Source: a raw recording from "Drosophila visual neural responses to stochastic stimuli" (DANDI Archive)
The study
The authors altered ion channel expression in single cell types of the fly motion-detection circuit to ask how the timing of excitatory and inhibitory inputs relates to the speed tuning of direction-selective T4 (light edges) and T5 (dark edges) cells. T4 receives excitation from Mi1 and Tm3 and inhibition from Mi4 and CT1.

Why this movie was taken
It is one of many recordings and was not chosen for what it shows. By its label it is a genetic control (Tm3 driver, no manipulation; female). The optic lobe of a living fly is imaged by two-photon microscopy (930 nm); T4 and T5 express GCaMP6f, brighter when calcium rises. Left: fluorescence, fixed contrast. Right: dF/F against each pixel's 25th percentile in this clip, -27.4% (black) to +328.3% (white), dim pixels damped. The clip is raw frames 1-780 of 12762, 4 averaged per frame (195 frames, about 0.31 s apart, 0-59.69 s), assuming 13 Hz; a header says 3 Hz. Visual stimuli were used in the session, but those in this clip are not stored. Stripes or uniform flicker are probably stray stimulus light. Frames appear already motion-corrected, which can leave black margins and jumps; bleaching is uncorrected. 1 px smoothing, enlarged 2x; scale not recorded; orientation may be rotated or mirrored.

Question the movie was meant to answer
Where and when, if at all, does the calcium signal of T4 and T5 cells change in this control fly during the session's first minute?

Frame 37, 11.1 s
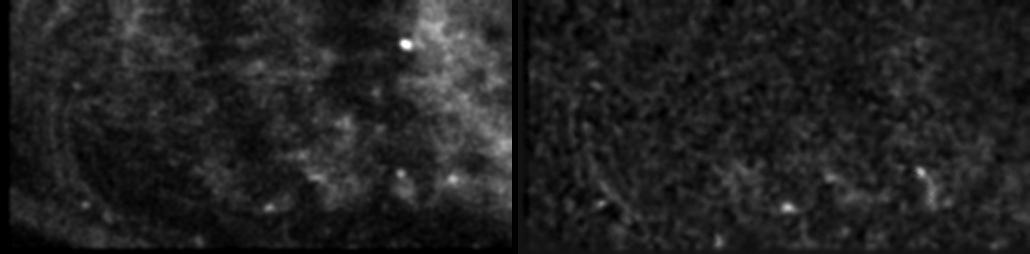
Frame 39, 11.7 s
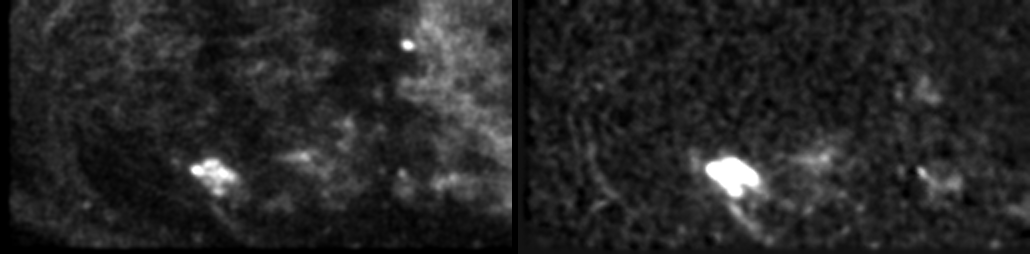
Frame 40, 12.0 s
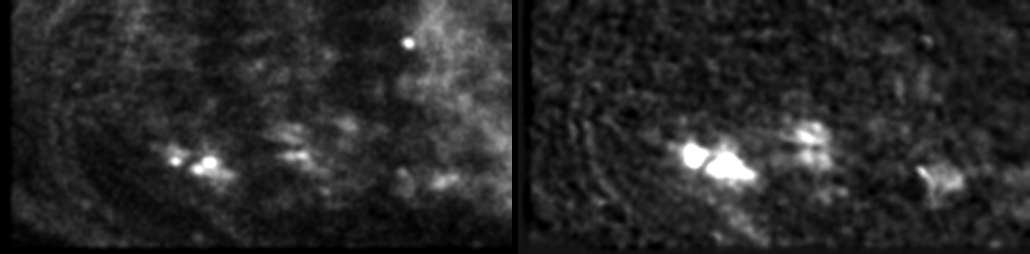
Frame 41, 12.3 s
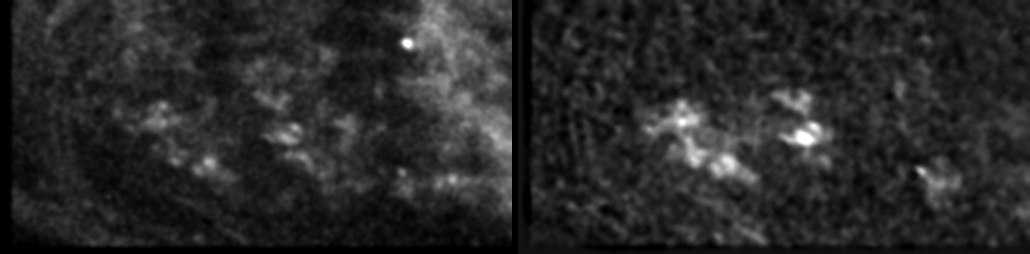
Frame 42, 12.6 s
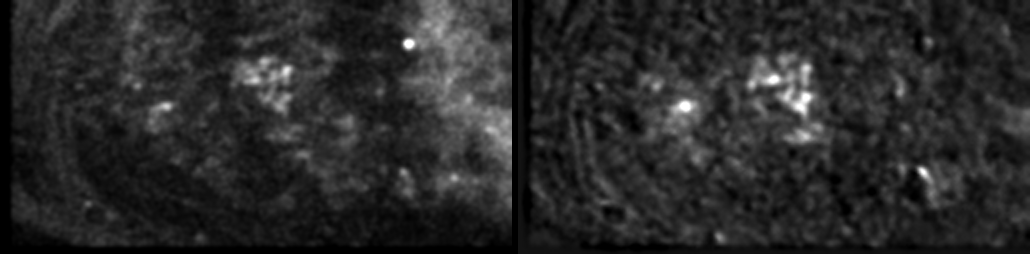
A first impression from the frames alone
One fast calcium wave travels in step through two separate strips, with a much stronger start in the far strip. Seen: from 11.1 to 13.2 s, compact groups of terminals load and clear one after another in both strips, in the same direction. The far strip's first clusters saturate the dF/F scale, while the nearer strip stays weaker and, at 11.7-12.6 s, its front seems slightly ahead. By 12.9 s the two fronts are roughly level. Known from other work: each lobula plate layer receives T4/T5 axons tuned to one of four directions. Inference: if the strips are layers with different preferred directions, one edge should not drive both well. Either both lie within one layer or two compatible layers, the edge moves obliquely, or the weaker strip shows non-preferred leakage. The small lead of the nearer strip could be a column offset, tilt of the edge, or a difference in response latency.

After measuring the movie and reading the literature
One moving edge lights up two motion maps
In one fly a wave of calcium ran once along two parallel bands of motion-sensing nerve endings at the same time, probably because a light edge crossed its screen; a strict test finds such paired waves in 2 of 5 other flies, and the cause of the pairing is untested.

T4 and T5 cells tell the fly brain which way edges move. Their terminals fill four layers of the lobula plate, each favouring one direction. The first reader saw one wave in two strips and asked whether a single edge should drive both.

The tests that would answer this cannot be run here. The stimulus is not stored, and this fly gave no wave to an opposite sweep. What follows about cause is inference.

The paired wave is real, once. Between 11.1 and 13.2 s both strips load in order at about 100-109 enlarged pixels per second. A filter that uses no event-chosen pixels gives z of 27 and 47, against at most 2.7 elsewhere, and 0 of 151 overlapping null windows pass the strict rule for both strips. A dimmer gap separates the strips. The claimed weakness of the nearer strip fails over much of the path, and its lead is half an averaged frame, too small to interpret.

Repetition is limited. By the same rule 7 of 30 events pass, in 3 of 6 flies: 5 of 5 in one Tm3 sister, 1 of 5 in the other, and 1 of 5 here; the two Mi1 controls and the Mi4-TNT fly pass none. At the 11 s event itself only one sister passes.

The timing points to the screen. Stray light rises and falls on one timetable in 6 of 6 flies. In 2 of 2 Tm3 sisters the left strip shows waves running up, up, down, down for the first four steps, using neighbouring sublayers for opposite directions. That fits a pair of opponent lobula plate layers serving both light and dark edges. Against a full account, the right strip shows no such split in either sister, offsets are mixed in the two Mi1 flies, and this fly answered only 1 of 4 steps.

The most likely reading, at about even odds for the final step, is one edge driving a layer in each of two pairs because it is oblique for this part of the eye or because tuning is broad. Leakage into the nearer strip is the main rival. Either is ordinary: many T4/T5 cells prefer diagonals, and diagonal gratings activate regions of both related cardinal directions. What is left as new is a single-sweep example, not a new effect. Why this fly ignored later steps is unknown. The source paper could not be opened.

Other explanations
1. Non-preferred leakage or surrounding neuropil signal in the nearer strip: about 25%. For: the right strip is weaker in both sister flies at event 1 (0.93 v 4.81; 0.54 v 3.60) and not separated by direction. Against in the main fly: the nearer strip is as strong or stronger over much of the path.
2. One continuous layer with one preferred direction: about 10%. For: same direction and speed. Against: dimmer gap in the main fly; two sublayers within the left strip in 2 of 2 Tm3 sister flies.
3. Far strip is a dendritic layer (medulla layer 10 or lobula) of the same cells: about 10%. For: fibres leave its first cluster. Against: the corresponding strip answers both light and dark steps in 2 of 2 sister flies; the main fly itself answered one step only.
4. Scattered light: under 3% (separate maxima and a strength ratio that reverses along the path).
5. Spontaneous wave: about 5%. For: this fly ignored 3 of 4 steps. Against: timing matches the light rise.
6. Nearer strip leads through response latency: about 10%. In 15982480 the lag sign follows direction in 4 of 4 events (-0.12, -0.23, +0.17, +0.18 s; the last on 7 rows), as a spatial offset predicts; in 15982815 it does not (+0.05, +0.06, -0.07, +0.12 s).

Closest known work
Nearest: PMC8769539 (Henning et al. 2022; opened, passages read): GCaMP6f in T4/T5 terminals, ON and OFF edges; most cells in layers A and B prefer diagonals, and tuning shifts with position. Same: cells, indicator, a basis for one edge driving two layers. Differs: tuning maps rather than a single-sweep wave in two layers. Left as new: only this one-sweep illustration.
PMC5047565 (Yue et al. 2016; opened, read in part): diagonal gratings activate regions overlapping those of both related cardinal directions. Differs: GCaMP5, gratings, no wave timing.
PMC5582866 (Haag et al. 2017; opened, passages read): four layers, near-identical preferred directions within a layer, direction selectivity about 0.8 for edges; speaks against strong opposite-direction leakage.
PMC5997761 (opened, passages read): anatomy of layers 1-4.
PMC13211874 (opened, passages read): begins T4/T5 recordings with edges in four directions; not evidence about this session.

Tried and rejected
Scatter, drift and uniform stray light (frame median subtracted). Replaced the circular path filter with an unmasked one and added a window null.
PROCESSING: averaging 4 raw frames (0.31 s) can hide or bias lags below a frame, so the half-frame lead is not interpretable. The dF/F panel clips at 328%, making the far strip look saturated; amplitudes here come from the left panel, itself 8-bit and slightly clipped at frames 39-40. Neither averaging nor the percentile baseline is likely to create ordered motion in two strips: the same processing gave 0 of 151 null windows. A single optical plane can miss other layers. The excerpt is 780 of 12762 raw frames, so repeats and other directions later in the session are unseen.
FAILED OR ADVERSE: no opponent split measurable in the main fly; local activity at 59.7 s is not a confirmed restart (patch map r 0.20; front fit r 0.48, wrong sign).

